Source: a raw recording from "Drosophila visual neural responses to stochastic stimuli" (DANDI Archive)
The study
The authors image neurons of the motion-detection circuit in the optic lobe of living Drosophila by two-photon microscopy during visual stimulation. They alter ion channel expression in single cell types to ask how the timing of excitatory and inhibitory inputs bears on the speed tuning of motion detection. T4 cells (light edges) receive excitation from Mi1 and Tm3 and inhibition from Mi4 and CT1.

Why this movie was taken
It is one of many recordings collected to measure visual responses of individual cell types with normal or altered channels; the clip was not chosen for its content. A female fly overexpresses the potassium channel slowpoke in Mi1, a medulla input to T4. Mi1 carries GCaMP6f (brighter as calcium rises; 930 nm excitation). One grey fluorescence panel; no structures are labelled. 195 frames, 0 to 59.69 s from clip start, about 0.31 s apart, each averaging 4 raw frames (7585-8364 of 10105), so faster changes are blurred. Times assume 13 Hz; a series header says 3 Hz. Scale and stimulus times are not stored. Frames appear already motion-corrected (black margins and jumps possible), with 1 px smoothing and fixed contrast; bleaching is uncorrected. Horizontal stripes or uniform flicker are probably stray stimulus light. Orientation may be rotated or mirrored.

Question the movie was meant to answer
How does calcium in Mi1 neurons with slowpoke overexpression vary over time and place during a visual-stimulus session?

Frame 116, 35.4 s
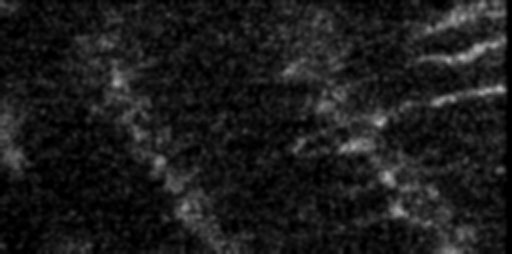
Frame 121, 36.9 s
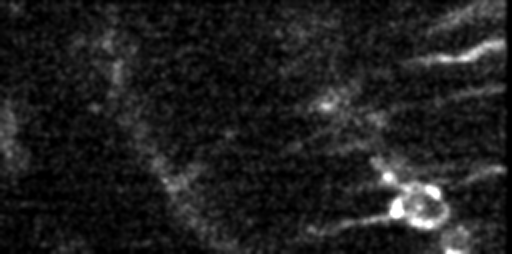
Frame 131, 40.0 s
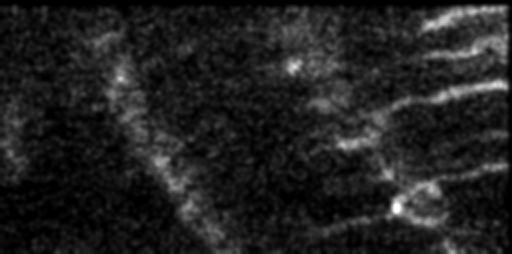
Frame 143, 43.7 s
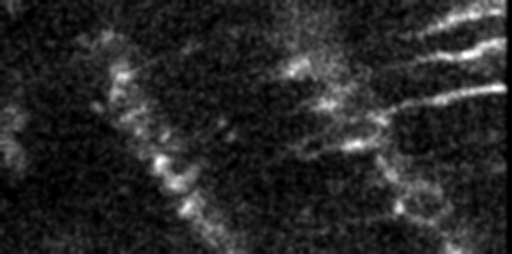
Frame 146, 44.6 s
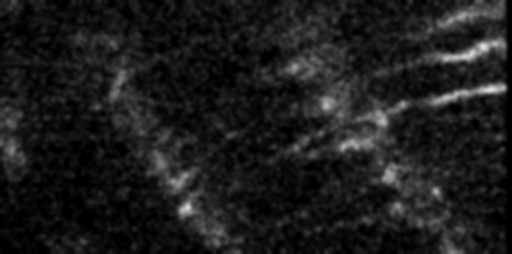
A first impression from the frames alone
One Mi1 cell enters a single, seconds-long high-calcium state in only one of six stimulus cycles. The frames show the ring, its beads and the inward process rising two- to threefold together at 35.7-36.9 s. They stay bright past 39 s, during the half-cycle when most cells are dim, then fall in two steps to about 41.5 s, overlapping the neighbours' recovery. The ring brightens less in the other five dim halves (for example at 58.2 s) and never reaches this level. GCaMP6f decay alone is faster than this plateau, so calcium was probably maintained. Mi1 is a graded columnar neuron expected to follow its column's light. A large, isolated and unrepeated plateau therefore suggests either a rare stimulus pattern on that column or an intrinsic regenerative or bistable calcium state. Extra slowpoke should shorten such a state if the channel is effective in this compartment. Image register at the onset argues against a lateral shift, but not fully against movement in depth.

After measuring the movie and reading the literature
One fly visual neuron brightens in some stimulus periods
One nerve cell in a fly's visual system really did glow about three times brighter for some four seconds, but the same cell also brightened less strongly at other times, so a response to something shown nearby is a better guess than a rare self-sustained state, although the cause could not be tested.

The cause cannot be tested here: the stimulus is not stored, and the available timing tests are not significant. What can be judged is the event and its claimed uniqueness.

Mi1 is a graded, columnar medulla neuron carrying light increments to T4 (established knowledge). Most imaged Mi1 structures alternate, about 5 s bright and 5 s dim. Stray-light stripes are stronger in dim halves in both clips of this fly (AUC 0.82 and 0.80; shift p = 0.14 and 0.12), so I infer that dim halves are the stimulus presentations.

The event is real. In one dim half a ring, rim bead, inward process and outer neurite brighten together; the ring reaches about three times its median and stays above half-maximum from 35.9 to 39.3 s. Lateral shifts are small and the rest of the image keeps its usual dim-half structure, so a focus change is unlikely. The rim bead is clipped, but the unclipped processes show the same elevation. Motion correction and four-frame averaging would not create a 12-frame rise in one cell; averaging can hide faster flicker inside the apparent plateau.

'Only one of six cycles' partly reflects the excerpt, 780 of 10105 raw frames. The clip opens with the same structures fading at the level seen after the large event (ring 290 against 288; 125-160 after other dim halves), so a comparable event probably ended just before. In the subject's other clip the same cell brightens at 3.4 and 30.8 s, less and more briefly. Over both clips the ring exceeds 1.5x in 4 of 12 dim halves, and about 3x in 1 of 12. The adjacent cell may contribute to the smaller events.

All 4 observed onsets lie in dim halves, and the large event falls as its half ends. That fits a local visual response, my best guess at about 50%. Against it, 4 of 4 gives p = 0.13, the plateau would fit inside a half-cycle by chance 17% of the time, and the nearest structures rise only weakly. An intrinsic plateau is not excluded, though graded repeats argue against a fixed bistable level. The cell also barely follows the population cycle, so an unhealthy, off-axis or non-Mi1 cell remains possible.

The nearest opened paper reports sustained Mi1 calcium ending at light offset; only the size and rarity of one event in one cell are left as new. Nothing can be said about slowpoke without control Mi1 cells. The source paper could not be opened. The stimulus file would decide.

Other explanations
1) Intrinsic regenerative or bistable calcium state, perhaps triggered by the stimulus (about 15%). For: about 3x, about 4 s, a size unique among 12 dim halves; timing tests do not exclude chance coincidence with the half-cycle. Against: smaller, briefer repeats (1.5-2.5x), stepwise rise with a dip, falls as the half ends.
2) Non-visual or state-dependent activity, an unhealthy cell, or a non-Mi1 cell labelled by the driver (about 25%). For: the ring barely follows the neighbours' 10 s cycle (-0.05 to 0.14 with upper ROIs outside the event). Against: 4 of 4 observed onsets in dim halves, though p = 0.13.
3) Movement in depth or registration jump (about 3%). Against: unchanged structure elsewhere, small shifts, ring visible throughout. There is no structural marker.
4) Stray light (under 2%). Against: confined to one cell, background flat.
5) Overlap with the neighbouring cell: the upper ring arc brightens with the adjacent bead (0.67-0.69), so small ring events at 58 s and 30.8 s may be partly the neighbour's. The main event and the frame-1 tail show the clean ring with its own processes.
6) Slowpoke effect: untestable without control Mi1.

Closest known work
Nearest opened: PMC13211874 (passages): Mi1 GCaMP6f shows a transient at light onset falling to a sustained plateau and returning to baseline at light offset, and Mi1 has spatiotemporal receptive fields mapped with ternary noise bars. Same: cell type, indicator, sustained calcium that ends with the stimulus. Differs: averaged responses, no slowpoke, no single large event against dim neighbours. Left as new: only the size and rarity of one event in one cell. PMC6823504 (opened at passages): Mi1 voltage and glutamate at about 13 Hz under full-field stochastic flicker; filters, not events. PMC7655108 (opened at passages): receptor and channel localisation; nothing on Mi1 plateaus in the passages read. PMC11452489 (not opened; abstract only): plateau depolarisations in cultured spiking neurons. PMC9474608: source, could not be opened.

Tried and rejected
All tests that went against or failed to support the stimulus reading: circular shift of dim-minus-bright ring mean (p = 0.14, 0.11); event peaks in dim halves 4 of 4 (p = 0.13); chance containment of the plateau in a half-cycle (17%); stripe band locking (AUC 0.82, 0.80, but p = 0.14, 0.12); weak rise of nearest structures. The first stripe index failed; the later band was picked post hoc in this movie and then applied to the second clip. Half-cycle phase was fitted to the neighbours' traces. Counting 13 of 13 and 6 of 6 frames as evidence was dropped, since they come from only three events. The rim bead's flat top was dropped (clipping). Searches for bistable or plateau Mi1 calcium found nothing matching. Could not be run: stimulus alignment, receptive field, red marker, unmanipulated control, full recording.

